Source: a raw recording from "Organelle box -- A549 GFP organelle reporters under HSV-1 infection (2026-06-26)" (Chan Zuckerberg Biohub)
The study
Live A549 human lung adenocarcinoma cells, each well carrying one GFP-tagged organelle marker, are left uninfected or given mCherry-tagged herpes simplex virus 1 (HSV-1) at MOI 3 and imaged by spinning-disk confocal. With this marker there are 32 infected fields (wells B1, C1) and 9 uninfected fields (well A1).

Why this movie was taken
It is one infected field from well C1 in a collection made to follow organelles with and without virus; it was not chosen for what it shows. Top left: GFP-NPM1, a nucleolus marker (maximum projection, which may miss part of the cells' depth). Top right: label-free phase, one plane. Bottom left: viral mCherry, which fills infected cells, one plane. Bottom right: Hoechst (DNA), one plane. Seven frames, at 0, 3, 6, 9, 12, 15 and 18 h after virus was added; 0.352 µm per pixel. Fluorescence has gamma 0.7 and fixed contrast, and bright parts can saturate. Bleaching, drift and focus are uncorrected. Cells can move, divide or detach unseen between frames.

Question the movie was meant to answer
Do the NPM1 signal, DNA staining, cell appearance and viral mCherry change over 18 h after virus is added, and if so when and in which cells?

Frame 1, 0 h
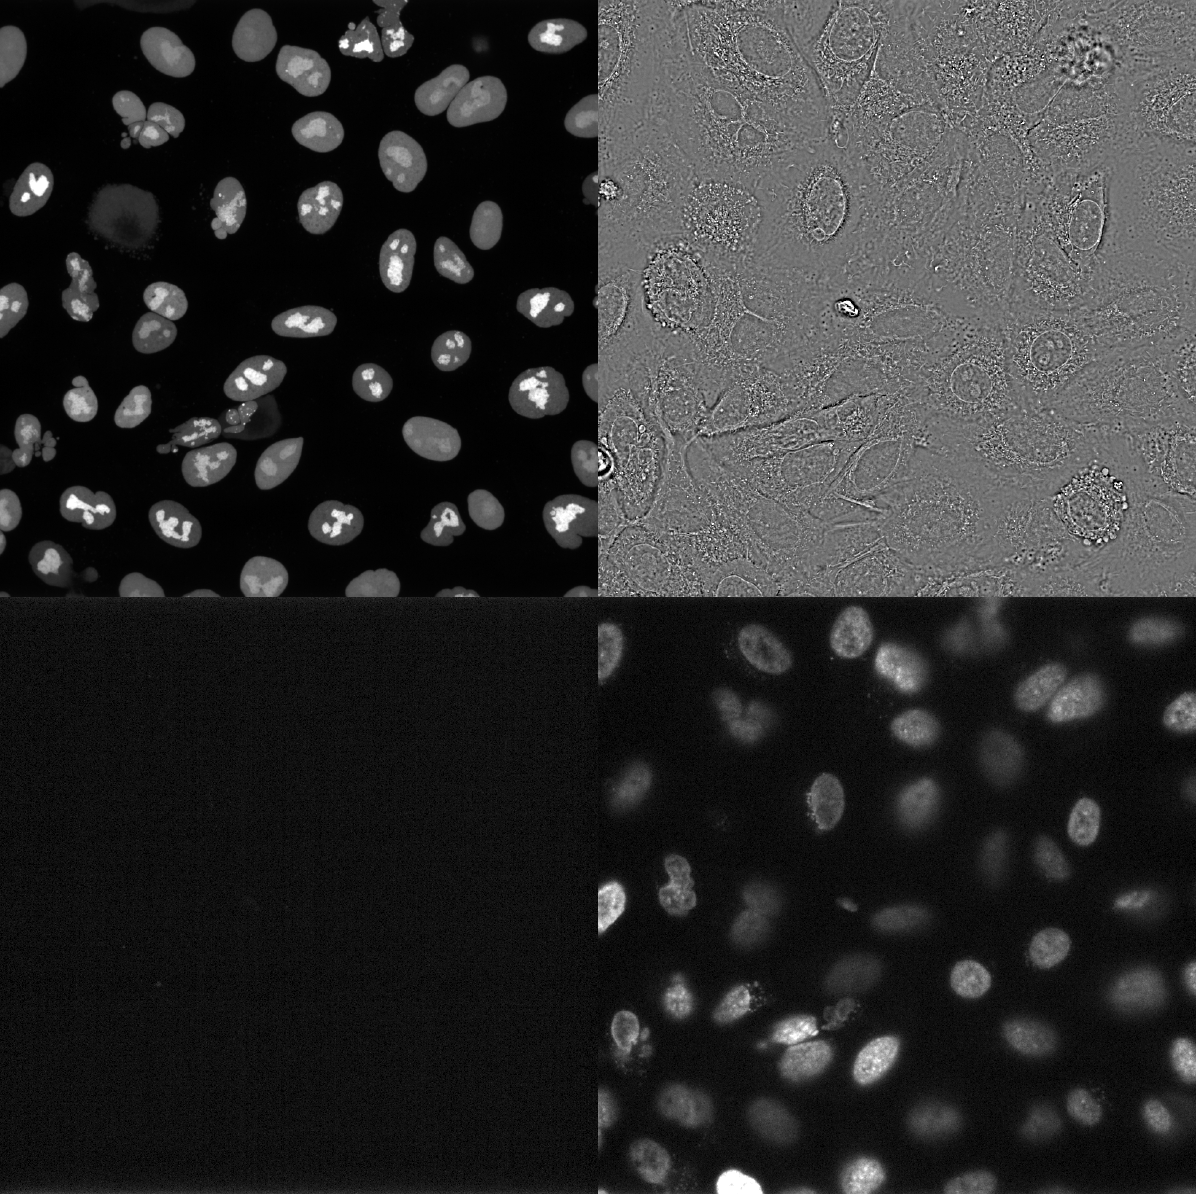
These A549 lung carcinoma cells build ribosomes in nucleoli, condensates that form around active rDNA. NPM1 is concentrated in their outer granular component, where it helps assemble ribosomal subunits, and it also exchanges with a nucleoplasmic pool. HSV-1 delivers its genome into this same nucleus. In other work, its replication compartments expand there and push host chromatin to the periphery (PMC5378911), and the virus redistributes NPM1 with the help of its protein UL24 (PMC3019417). The experiment asks whether, and in which cells, NPM1 and DNA change as viral mCherry appears.

At 0 h the cells show no detectable viral mCherry, as expected before viral genes are expressed, so this is close to a baseline. Most cells are spread in a near-continuous layer. Their nucleoli are compact or irregular NPM1-rich bodies above a nucleoplasmic haze, but the contrast varies: some nuclei have brilliant nucleoli, while others are nearly uniform, probably reflecting different reporter levels or nucleolar states. Hoechst fills mostly smooth oval nuclei, with single-plane focus explaining some dimness.

The population is not pristine. Several nuclei are lobed or accompanied by small fragments, and one cell has faint NPM1 throughout a large rounded body with no Hoechst-stained nucleus or chromosomes in this plane, perhaps a dying cell or one that has lost its nucleus. These abnormalities precede visible infection and cannot be credited to later viral expression.

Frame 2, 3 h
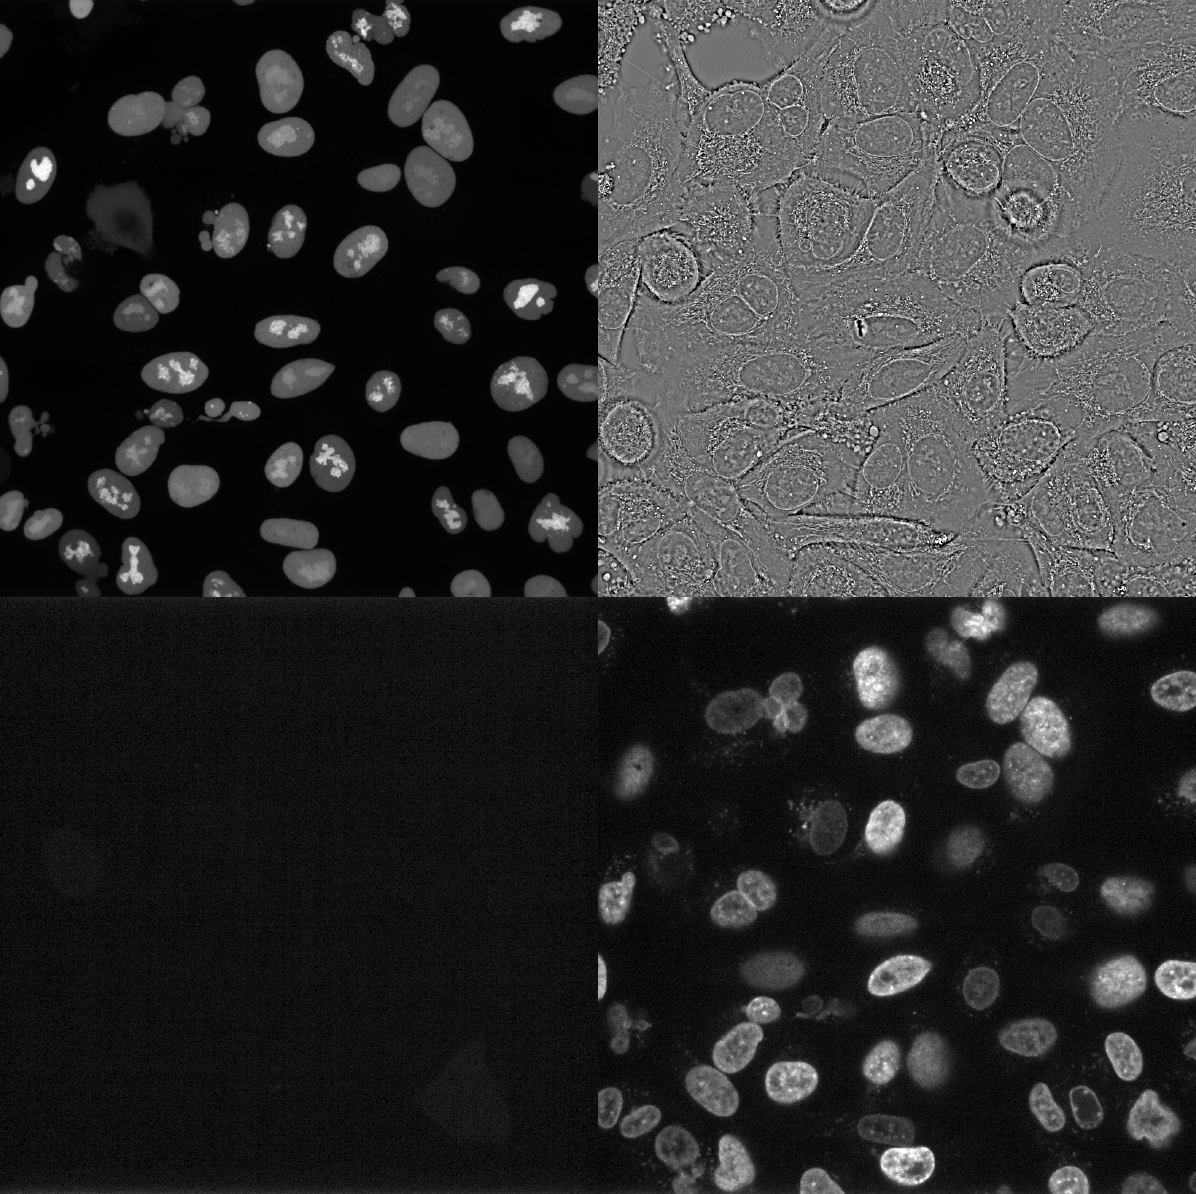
Infection is probably reaching viral gene expression in its first cells. mCherry is barely above background in two of them: a cell at the left whose fragmented nucleus already looked abnormal at 0 h, and a spread cell toward the lower right. A nucleus in the second cell's territory now has Hoechst concentrated at its rim. The probable same nucleus was filled with DNA at 0 h, so the hollowing is new and fits chromatin being pushed outward by virus, whereas its NPM1 was already nearly diffuse.

Across many mCherry-negative nuclei, nucleoli that were smooth, compact bodies now look rougher and more broken up, and they lose contrast against the nucleoplasm: the brightest NPM1 in a typical nucleus falls by about a third. Uninfected cells imaged on the same schedule show no such fall, so imaging alone does not explain it. The granular component is probably loosening before the reporter can be detected, although a response to the inoculum itself is not excluded. Sharper Hoechst detail probably partly reflects better focus.

Several cells have rounded and a first small gap has opened in the layer. The cell with diffuse NPM1 has become angular and still shows no nucleus.

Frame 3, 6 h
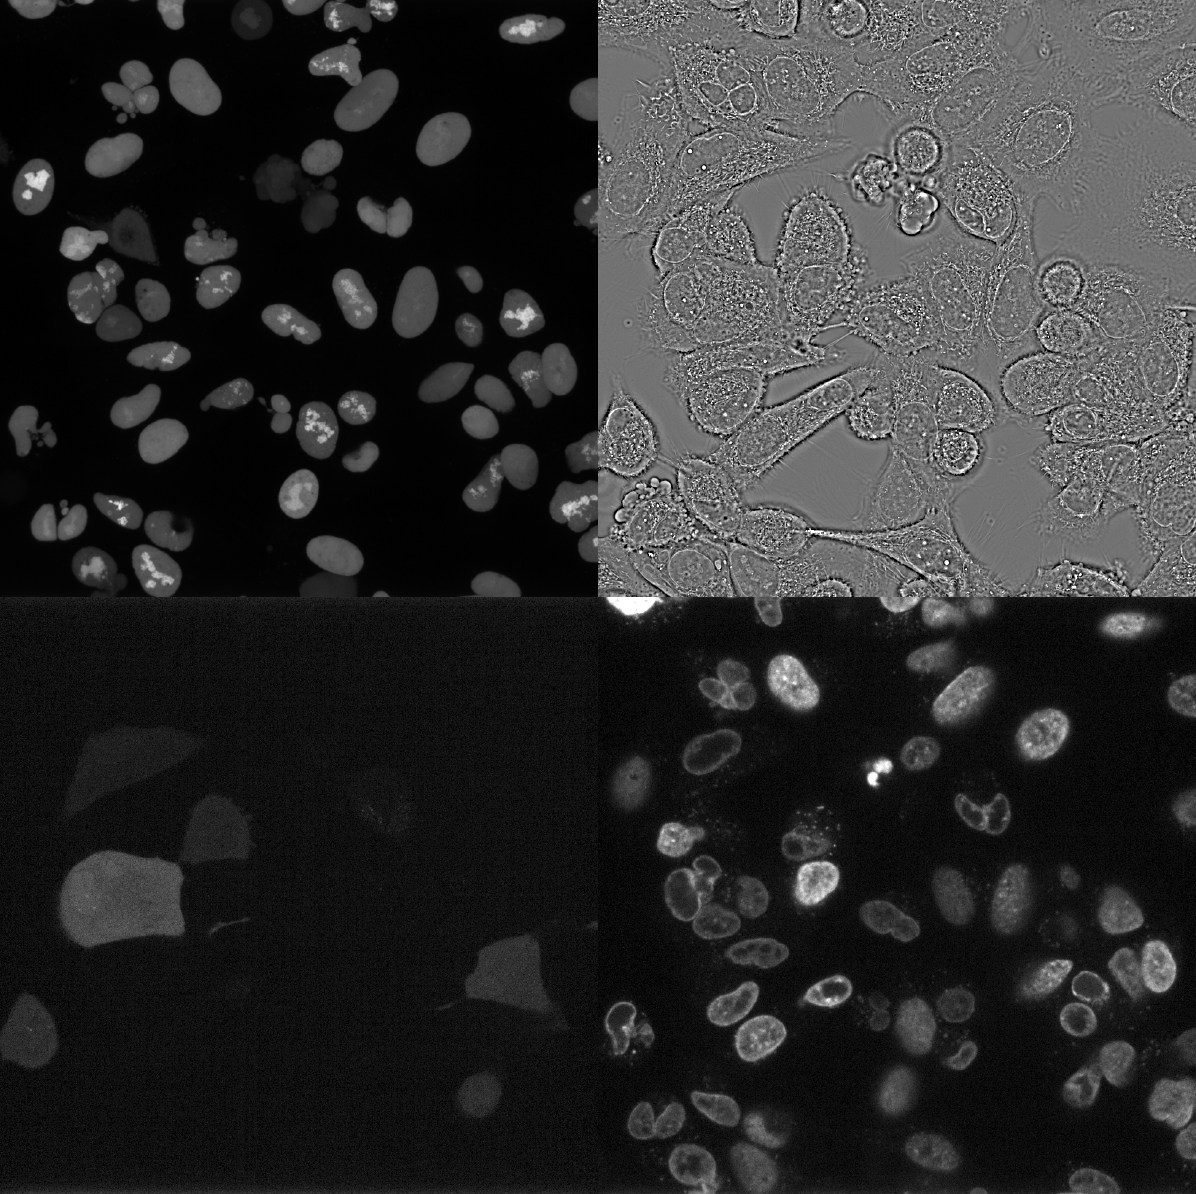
Viral gene expression has spread to more cells and brightened: at least six now carry clear mCherry, the strongest at left. Its mCherry already spans about four nuclear bodies, so this cell is either multinucleate or has fused with neighbours. Large displacements make matching these to the two faint cells at 3 h uncertain.

In most mCherry-positive cells, Hoechst forms a thin rim around a dark interior, whereas many negative nuclei remain filled. That association strengthens the earlier suggestion of chromatin being pushed outward, probably by growing viral replication compartments. NPM1 in several of these nuclei is nearly uniform, but the brightest cell keeps NPM1-rich pieces near its nuclear edges, so nucleolar loss is not uniform. More than half of the mCherry-negative nuclei now also lack strong nucleolar contrast, against roughly one in ten in uninfected fields, so many are probably infected below mCherry detection; a few negative nuclei are hollow as well.

The layer has opened into gaps as cells retract and round up, while uninfected layers close their gaps over the same hours. One blebbing cell has intensely condensed DNA and faint, dispersed NPM1, suggesting apoptosis, yet no detectable mCherry, so its cause is unclear.

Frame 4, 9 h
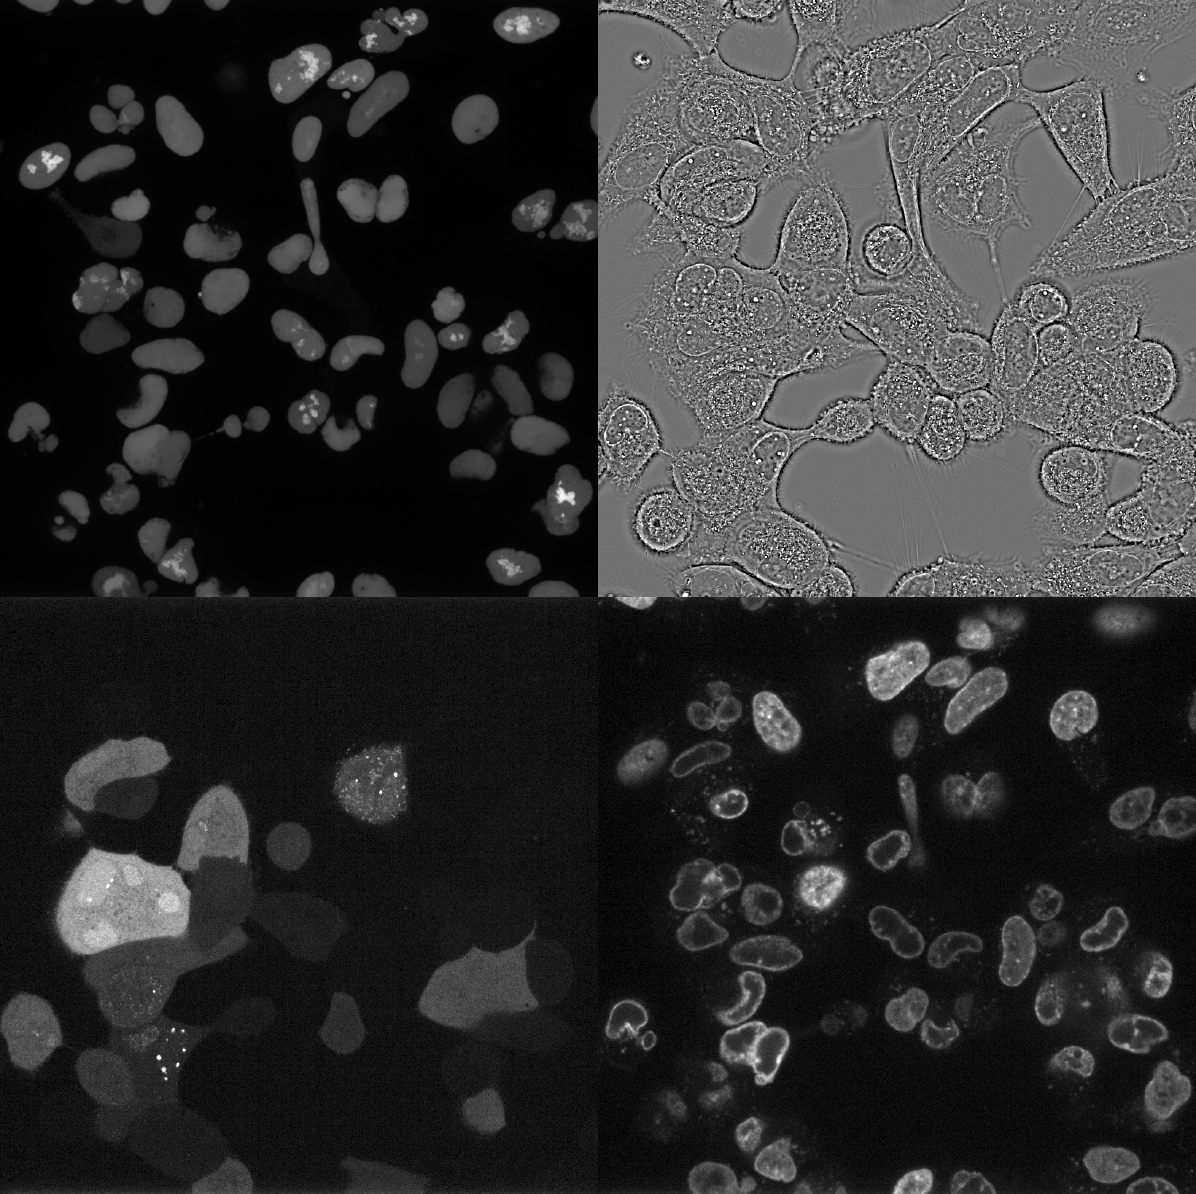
Infection has moved from scattered cells to much of the layer: about twenty-five cells now carry mCherry, covering more than half of the nuclei, and several are far brighter, while the upper group remains mostly negative, with filled chromatin and, in some nuclei, brilliant nucleoli. The brightest cell, whose mCherry was already spread over several nuclear bodies at 6 h, now concentrates it in those nuclei.

Three nuclei that can probably be followed link nucleolar loss to infection. Beside the brightest cell, two mCherry-negative nuclei with NPM1-rich bodies at 6 h now lie in faintly positive cells, with a hollow, rimmed Hoechst pattern; one has nearly uniform NPM1, the other dimmer pieces. The third, also newly positive, has lost its nucleolar contrast too, yet its DNA still fills it. NPM1 dispersal can therefore precede visible chromatin displacement, probably as infection disrupts the granular component before replication compartments fill the nucleus. A few hollow nuclei still keep NPM1 bodies, so this order is not universal.

The condensed, blebbing cell is gone, probably detached.

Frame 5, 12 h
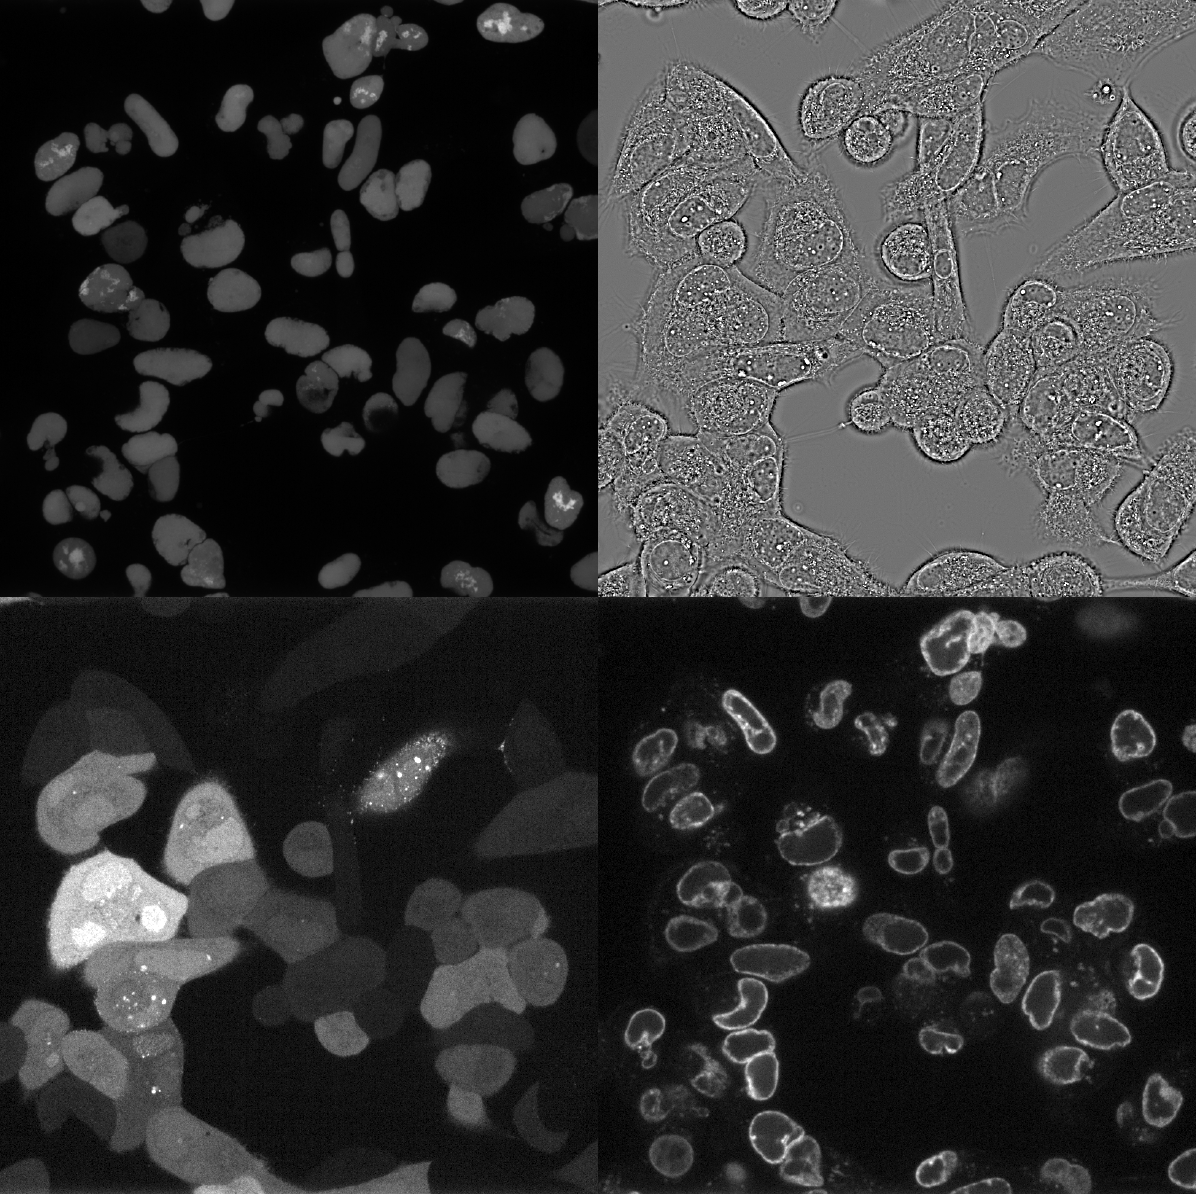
Infection now reaches most of the layer, including the upper group that was largely negative: many of its cells carry faint mCherry, while cells already positive are generally brighter. This staggered onset could reflect asynchronous initial infection or spread from neighbours.

The large upper nucleus that had filled chromatin and brilliant nucleoli at 9 h now has nearly uniform NPM1 and a Hoechst rim, and only faint mCherry lies over its territory. Probable matches at the left and right edges likewise gain faint mCherry as their nucleoli dim or break into pieces. Both nuclear changes can therefore develop within one interval, probably as replication compartments expand and granular components disperse. The brilliant nucleoli that persist lie mainly in cells without clear mCherry.

Coupling is still imperfect. Beside the brightest cell, one positive nucleus with diffuse NPM1 keeps coarse, filled DNA, while the brightest cell itself retains NPM1 pieces.

In the central cluster, rounded cells that had distinct borders at 9 h have probably fused: the border between at least two of them is gone, and one even, faint mCherry signal fills a common body with their nuclei at its edge. Many other cells are rounded and clustered, but most remain attached.

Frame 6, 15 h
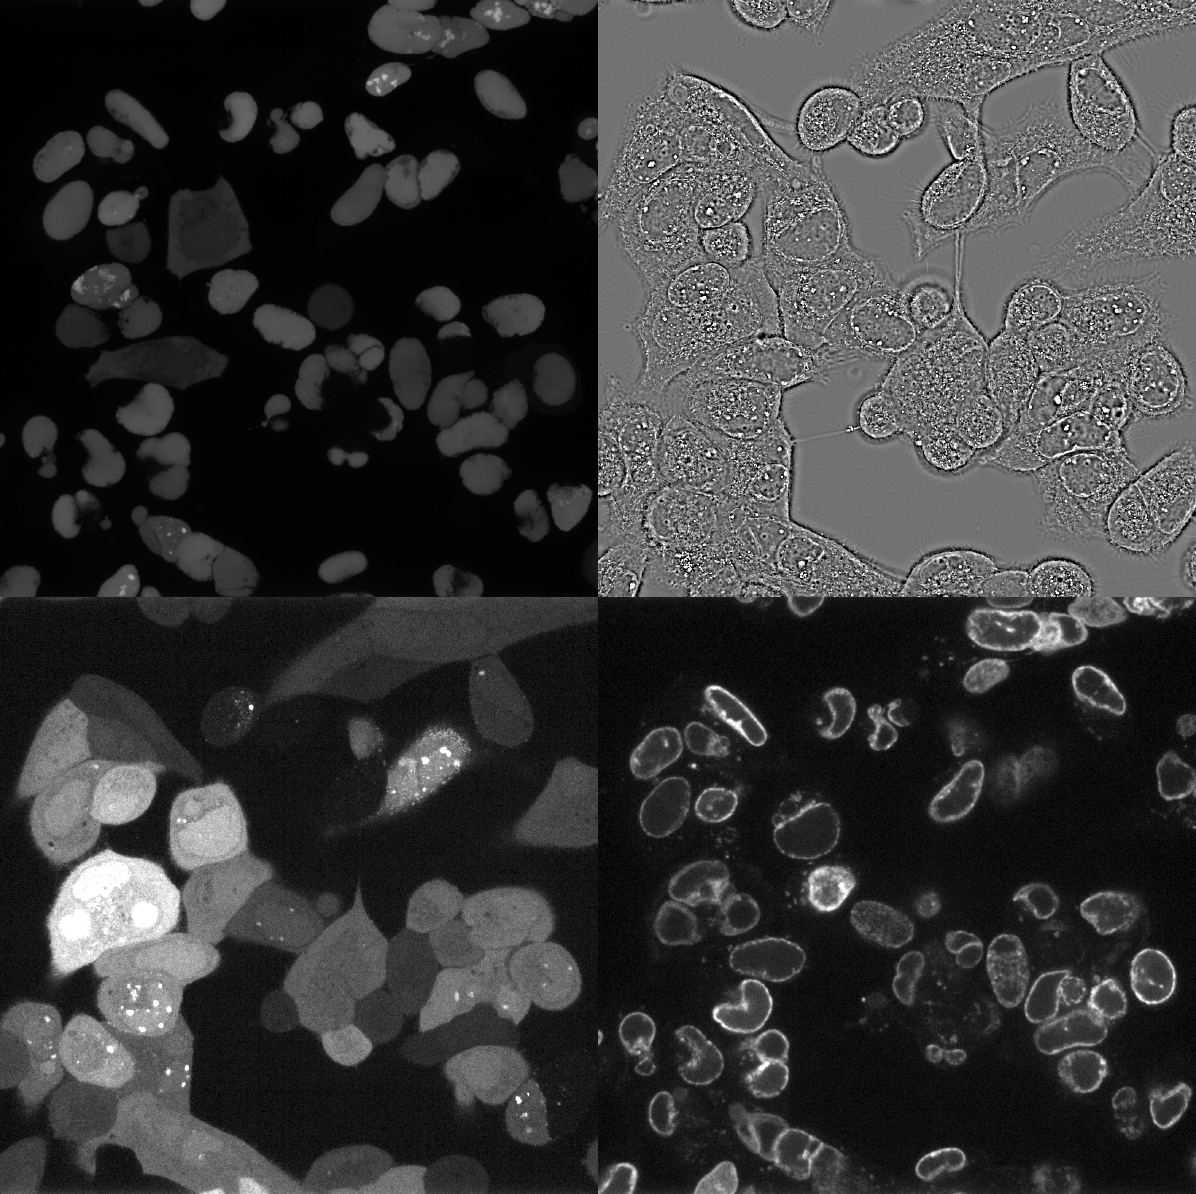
Infection is now moving from dismantling nucleoli to a failing nuclear boundary. In two mCherry-positive cells flanking the brightest one, NPM1 that was confined to the nucleus at 12 h now dimly fills the whole cell, tracing its polygonal or spindle outline, while the nuclear signal falls to about a quarter to a third. A rounded cell near the right edge shows an earlier stage, with dim NPM1 around a still brighter nucleus. All three keep a Hoechst rim, so chromatin stays at the periphery while this protein escapes. Probably the nuclear envelope has become leaky or NPM1 import has failed; the rim alone does not prove that the envelope is intact.

Nucleolar loss also continues: a left-edge nucleus with bright NPM1 pieces and a Hoechst rim at 12 h is now nearly uniform as its mCherry rises. A lower-right nucleus loses its brilliant nucleolus without clear mCherry, so reporter detection can lag. The brightest cell still keeps NPM1 pieces.

mCherry rises across most cells, with more puncta in several. The central, probably fused body, already continuous at 12 h, has brightened and spread, with nuclei still lying around its edge, although overlapping cells could look similar.

